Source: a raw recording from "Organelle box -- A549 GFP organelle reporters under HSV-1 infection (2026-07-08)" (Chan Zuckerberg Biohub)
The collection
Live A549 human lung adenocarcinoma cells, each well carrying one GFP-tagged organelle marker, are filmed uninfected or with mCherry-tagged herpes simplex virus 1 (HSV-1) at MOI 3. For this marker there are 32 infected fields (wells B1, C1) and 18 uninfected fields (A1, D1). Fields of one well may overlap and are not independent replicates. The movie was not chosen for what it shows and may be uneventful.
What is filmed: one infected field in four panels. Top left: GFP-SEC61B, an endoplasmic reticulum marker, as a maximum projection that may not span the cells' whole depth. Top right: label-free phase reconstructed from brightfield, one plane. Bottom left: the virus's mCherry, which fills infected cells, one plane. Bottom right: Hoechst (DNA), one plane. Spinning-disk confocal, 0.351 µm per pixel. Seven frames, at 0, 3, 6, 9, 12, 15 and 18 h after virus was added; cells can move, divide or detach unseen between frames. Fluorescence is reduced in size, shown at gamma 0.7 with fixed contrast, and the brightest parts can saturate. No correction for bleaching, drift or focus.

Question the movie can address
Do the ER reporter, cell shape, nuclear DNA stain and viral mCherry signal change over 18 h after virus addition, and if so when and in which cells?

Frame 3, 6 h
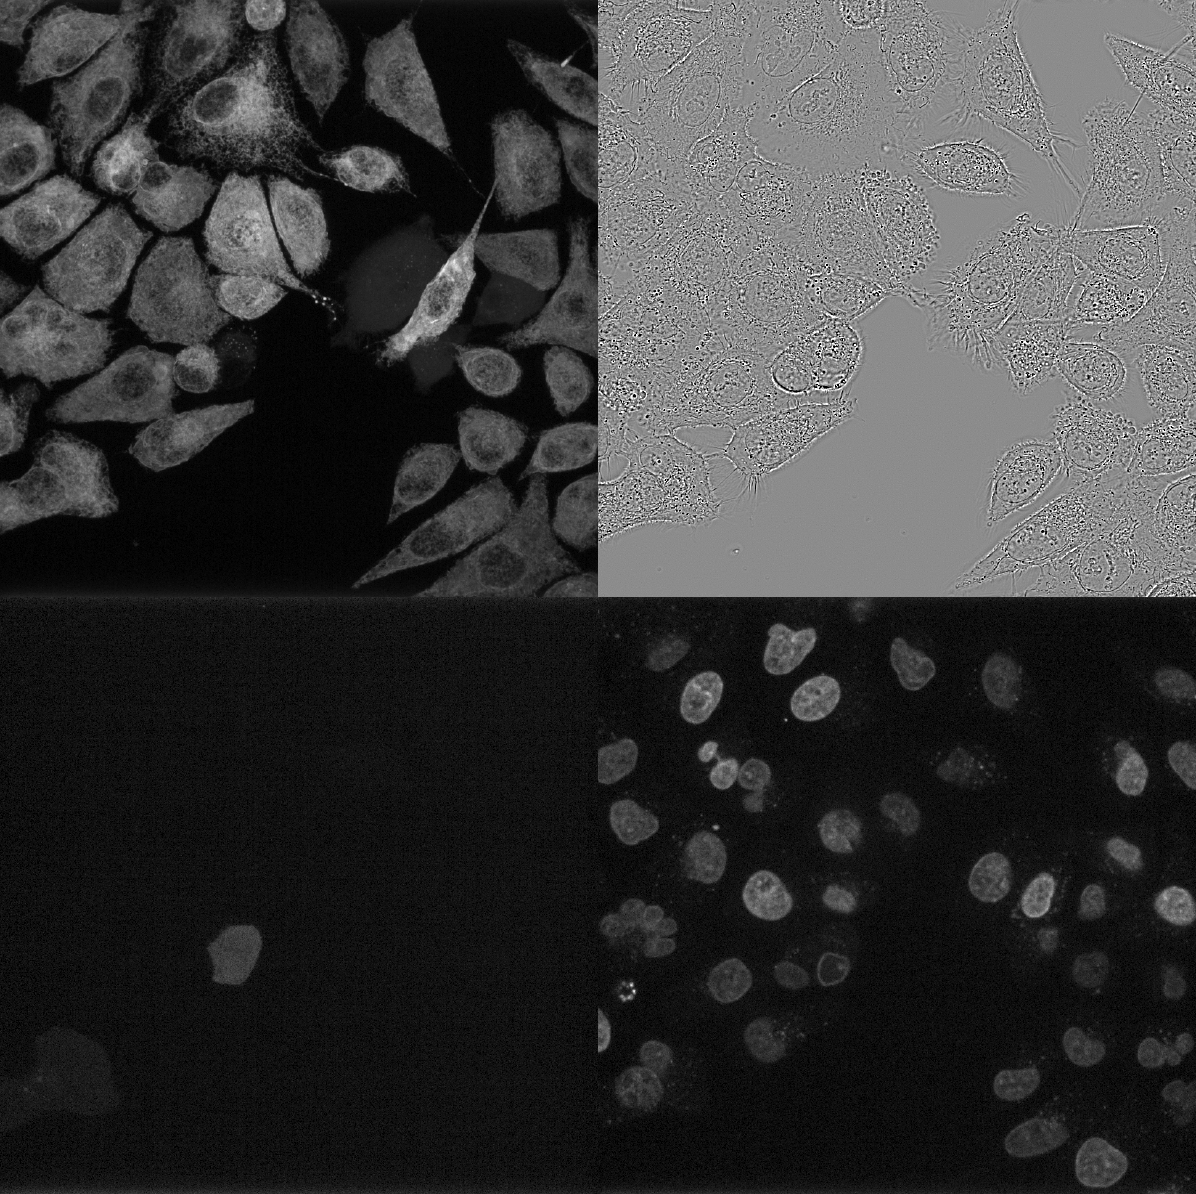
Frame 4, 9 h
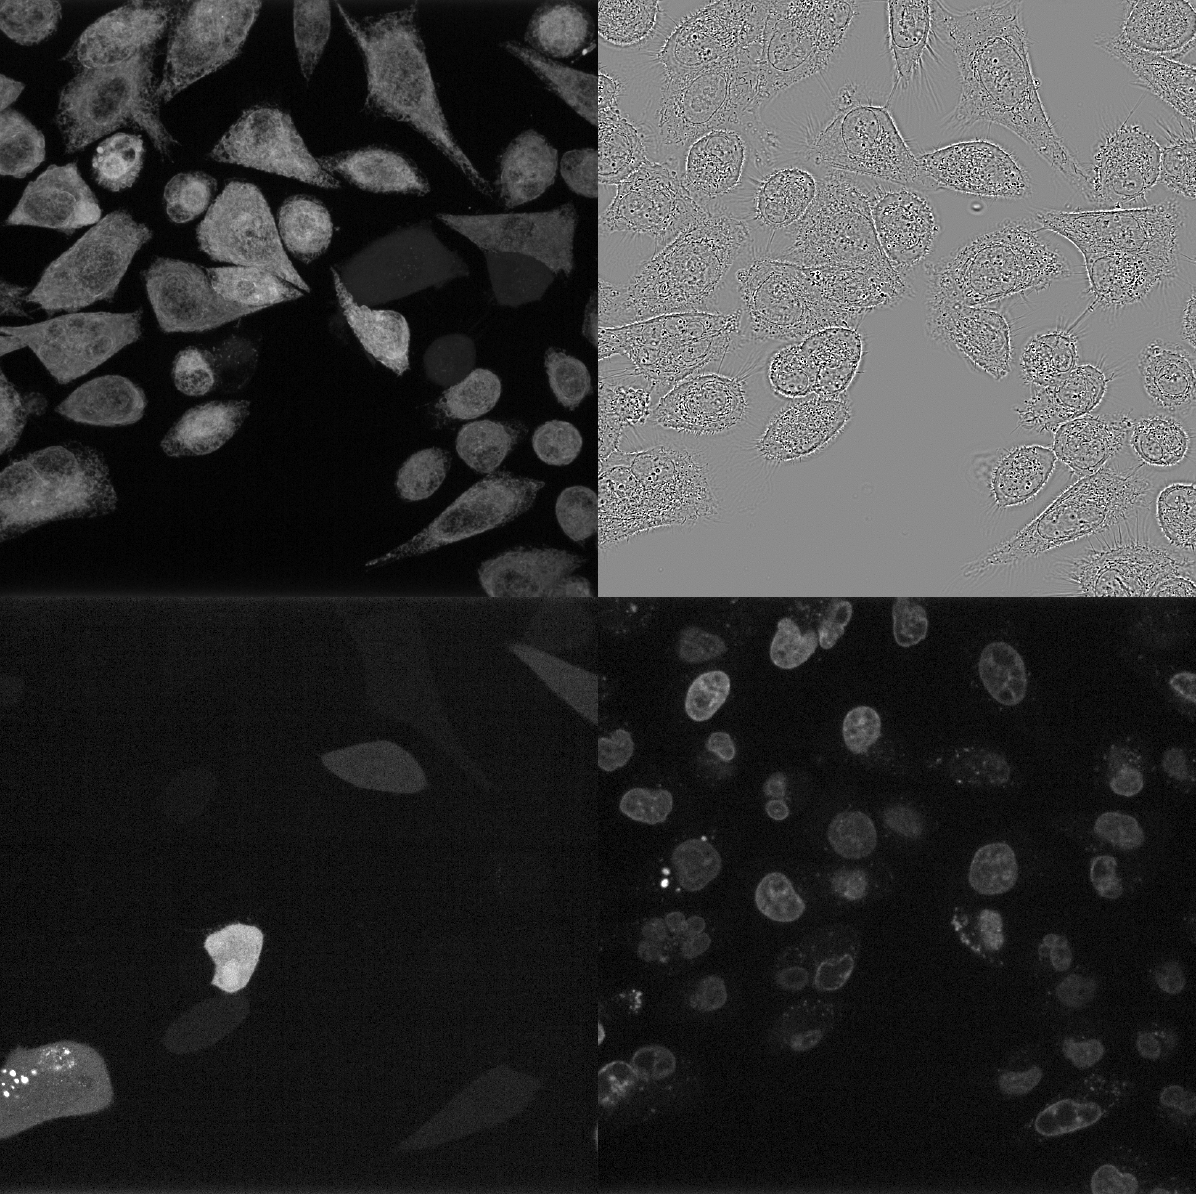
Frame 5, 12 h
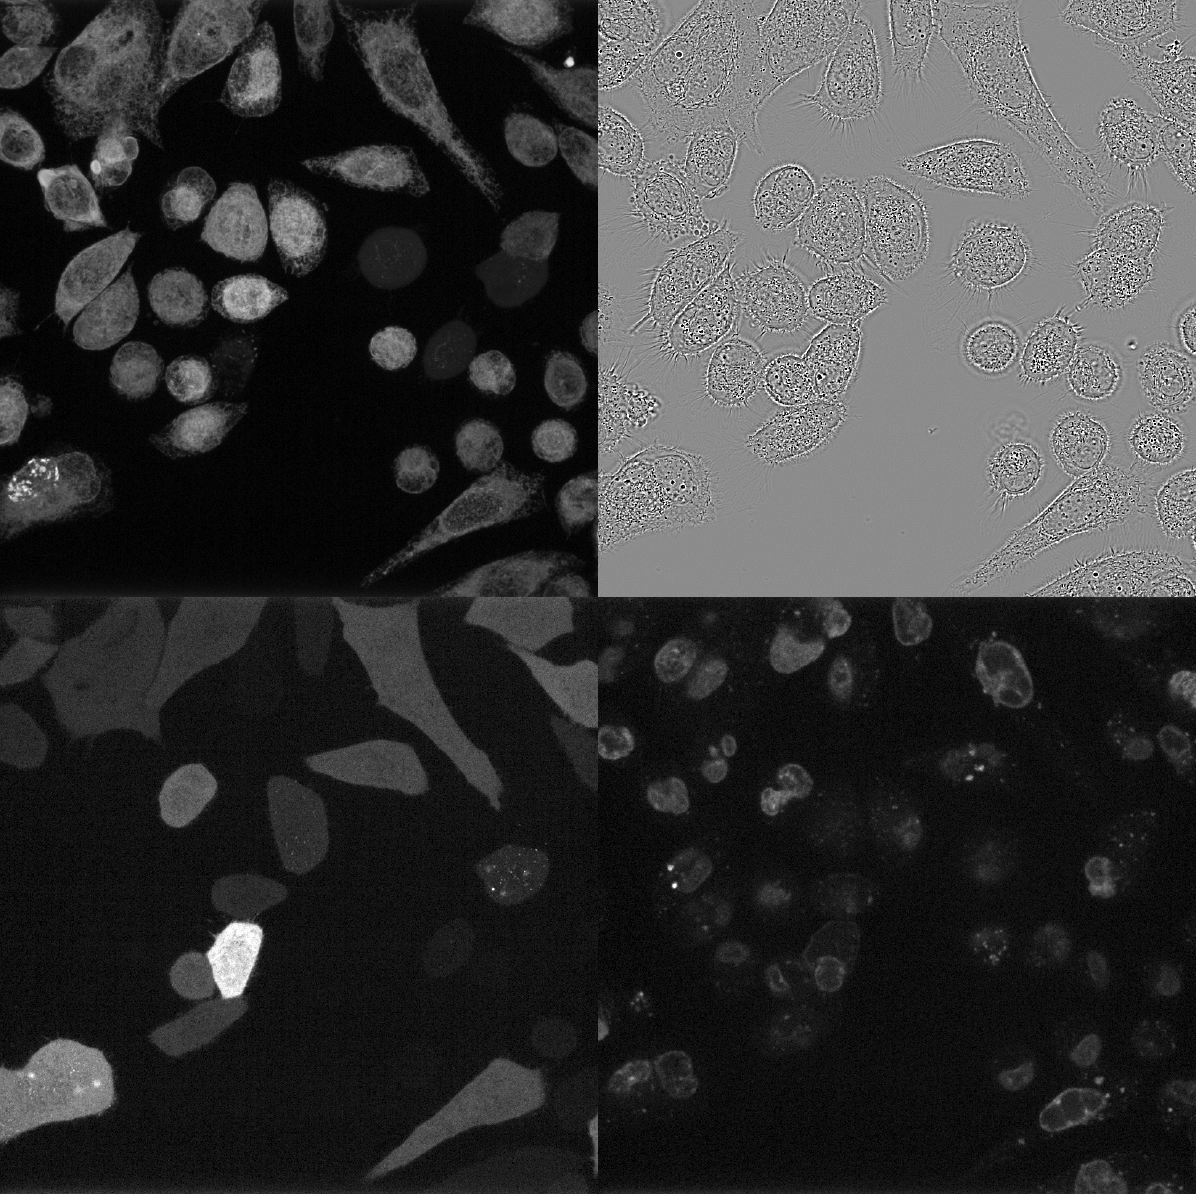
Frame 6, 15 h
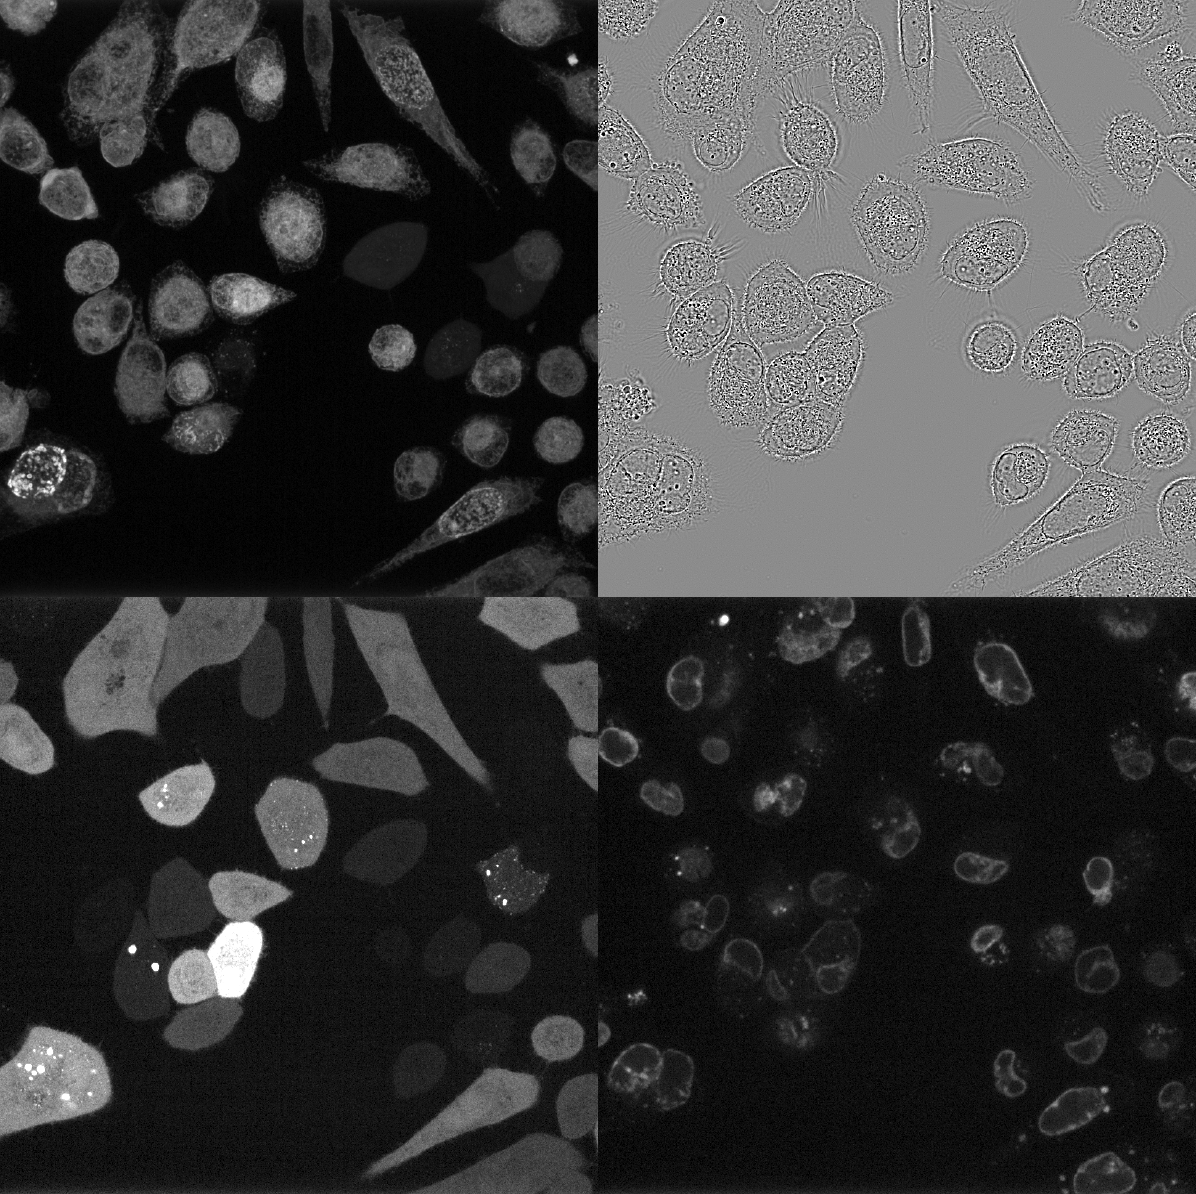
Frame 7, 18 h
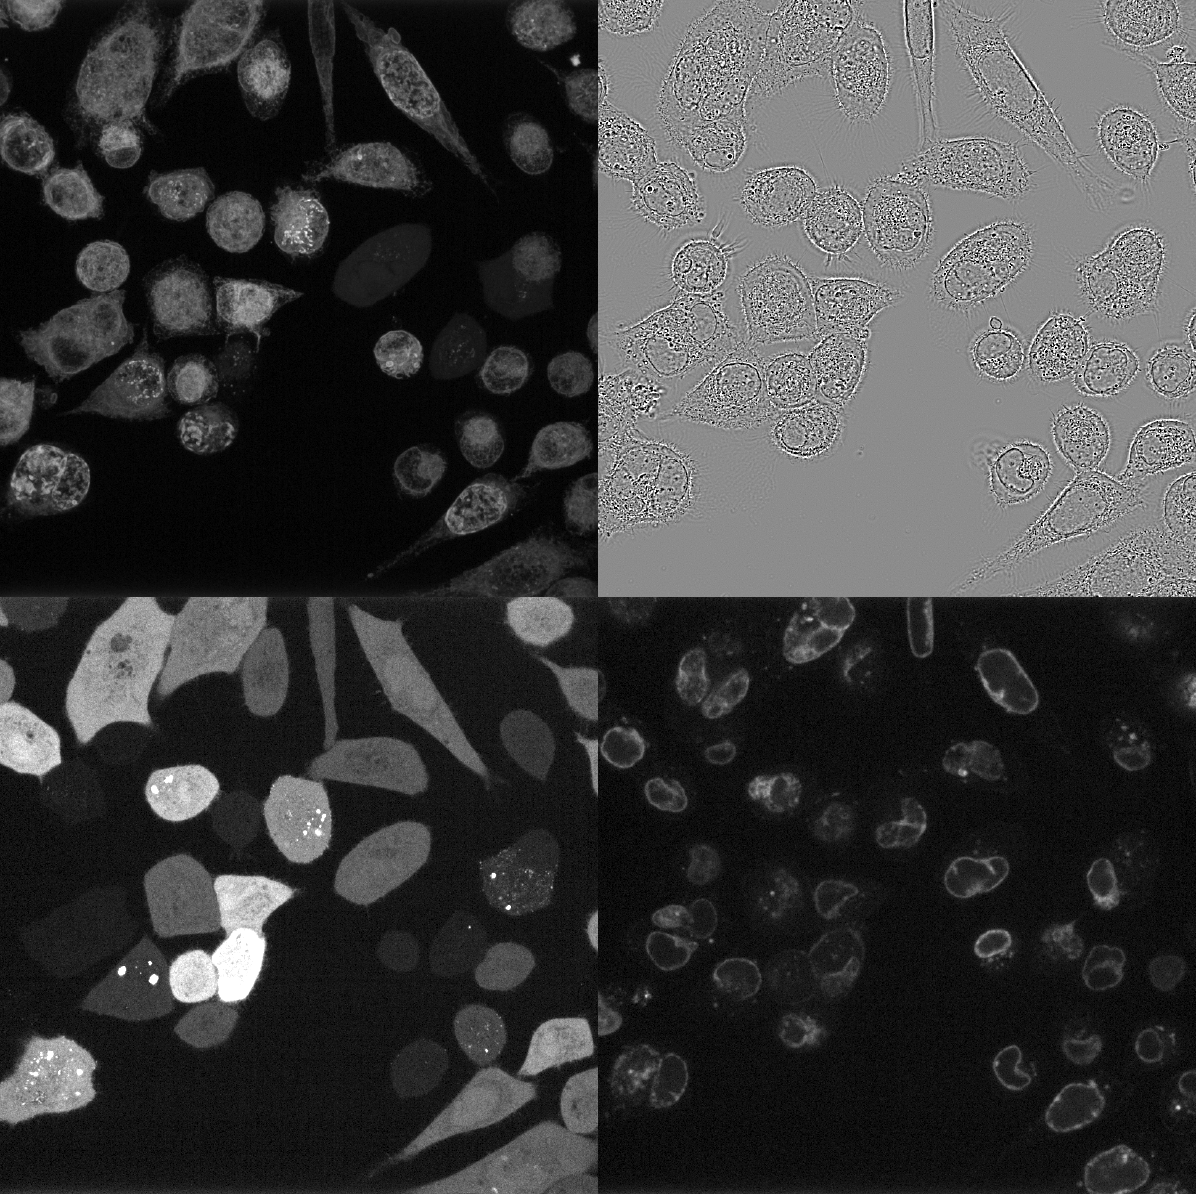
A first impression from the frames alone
ER patches form over one nucleus of a binucleate cell before the other. Seen: at 12 h dense SEC61B patches lie over one nucleus, at 15 h they envelop it and begin around the second, and at 18 h they extend across both. Both nuclei sit in one continuous mCherry-filled cytoplasm and both already had Hoechst-poor interiors at 9 h. Inference: the trigger for ER or nuclear-envelope remodelling may be local to each nucleus, for example its own stage of replication or capsid egress, rather than set by the level of viral protein in the cytoplasm. The cell acts as its own internal control.

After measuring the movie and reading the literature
Two nuclei, one infected cell, different ER timing
In a herpes-infected cell that probably formed when two separate cells fused, bright patches of an endoplasmic reticulum marker appeared over one nucleus one frame (about three hours) before the other, although both nuclei seemed to share one cytoplasm.

What cannot be tested here comes first: there are no z-stacks and no stain for viral genomes, egress complex or capsids, so the cause of the lag is untested. Scoring was by hand, not blinded, and no pairwise null from uninfected binucleate cells was run.

Late in infection some nuclei carry bright SEC61B patches in their footprint: texture exceeds 0.26 in 5 of 66, 13 of 88 and 20 of 85 segmented nuclei at 12, 15 and 18 h (segmentation imperfect). No such patches were evident in the two uninfected fields viewed at 18 h, although the uninfected tail overlaps on both metrics.

The described sequence is seen. In the lower-left cell, L has 301 bright pixels at 12 h and R none; texture is 0.32-0.38 against 0.17-0.22. R's texture rises at 15 h, though its patches stay much dimmer (3 bright pixels at 15 h, 23 at 18 h). mCherry is slightly higher over the late nucleus. Bleed-through, saturation and mask choice do not explain this. The maximum projection could contribute: it cannot place patches above, inside or below a nucleus and could miss some on R, but R's rim is sharp at 12 h. Hoechst and mCherry are single planes, so the different foci at 9 h could partly be focus.

The cell is probably a fusion product: separate cells at 0-3 h, one body at 6 h. Its nuclei may therefore have different infection histories, so it is not a clean internal control.

Of 9 multinucleate pairs scored in 4 infected movies, 3 had a nucleus above the uninfected puncta cutoff, in each case only one: 2 clear, 1 marginal, all in well B1. Only the main cell shows the second nucleus following. In B_1_8 cell a, one partner had no mCherry until 9 h and joined the shared level by 12 h; at 18 h the other nucleus has 16.5 puncta per 1000 px against 6.9.

Against the reading: cell a does not pass on texture; cell b reverses order at 15 h; puncta at 9 h in the main cell were higher on R; R's Hoechst clearing was not behind L's (1.30 vs 0.61), and foci area was similar. mCherry correlates weakly but significantly with texture. The C1 pairs are silent.

My best account is nuclei keeping separate infection stages after fusion (about 55%), an inference. Nearest opened paper: PMC9262197, which cites perinuclear ER condensation. What remains new is the lag between nuclei in one fused cell, not found in title-and-abstract searches; the UL34-ER paper could not be opened.

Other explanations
1) Nucleus-intrinsic difference (size, ploidy, replication rate, egress load) between equally infected nuclei: about 25%. For: main cell already fused by 6 h, both nuclei with voids at 9 h. Against: B_1_8 cell a, where one partner was mCherry-negative at 9 h. 2) Projection or position (z range, height, more ER overlying one nucleus): about 12%. For: GFP is a maximum projection of unknown depth. Against: R's rim is sharp at 12 h in GFP and Hoechst. Cannot be closed without z-stacks. 3) Adjoining or incompletely mixed cells: about 6%. Against: no visible mCherry or ER boundary at 9-18 h; at 6 h mCherry was not yet fully even (raw grey 21.6 vs 26.7, background 16.0). 4) Bleed-through, saturation, noise, mask choice: about 2%. The nature of the patches is a separate question: reporter aggregation or ER vesiculation in a failing cell is not excluded.

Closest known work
Nearest opened: PMC9262197 (passages), whose introduction states ER condensation around the nuclear rim in HSV-1 infection, citing Maeda 2017 on UL34 (PMC5446647, could not be opened). Same: ER concentrates at the nucleus. Left as new: the per-nucleus lag in one fused cell; the passages read do not address it. PMC4306828 (passages): INM folds and invaginations from before 9 h with a Us3-deleted virus; EM, mutant; candidate structure. PMC8412291 (passages): HSV-2 egress complex deforms the nuclear envelope; mechanism lead. PMC6406291 (passages): VAPB NE:ER ratio rises 1.18 to 1.80 by 16 h; fixed cells. PMC7948757: timestamp reporter virus; the search words found one unrelated passage. PMC6080407 (passages): ER/nuclear envelope/Golgi continuity by EM. Syncytium and heterokaryon searches gave nothing comparable in titles and openings.

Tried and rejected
Rejected as causes: bleed-through, saturation, mask placement, spill-over from L. Failed predictors: Hoechst rim/interior ratio and mCherry foci area in the main cell; mCherry foci across nuclei, rho 0.24, 0.05, 0.14, none significant at 0.05. mCherry level does correlate with texture, weakly but significantly: rho 0.25, 0.38, 0.22; p 0.043, 0.0003, 0.039 at 12, 15, 18 h, n=66, 88, 85, so cytoplasmic level is not ruled out as a contributor. Other 6 pairs all below the puncta cutoff, with uneven but sub-cutoff values in C_1_8 pair 2 (10.0 vs 5.8) and C_1_11 pair at 15 h (5.6 vs 10.0); the latter's texture is 0.15 vs 0.29 at 15 h and 0.22 vs 0.31 at 18 h without obvious patches, so texture also responds to ordinary ER mesh. Lower partner's pre-fusion mCherry in B_1_8 unreliable: raised background at the frame edge. Field overlap between B_1_1 and B_1_8: crude correlation maximum 0.22, not decisive. Not run: blinded scoring, pairwise null in uninfected binucleate cells, the other infected fields.

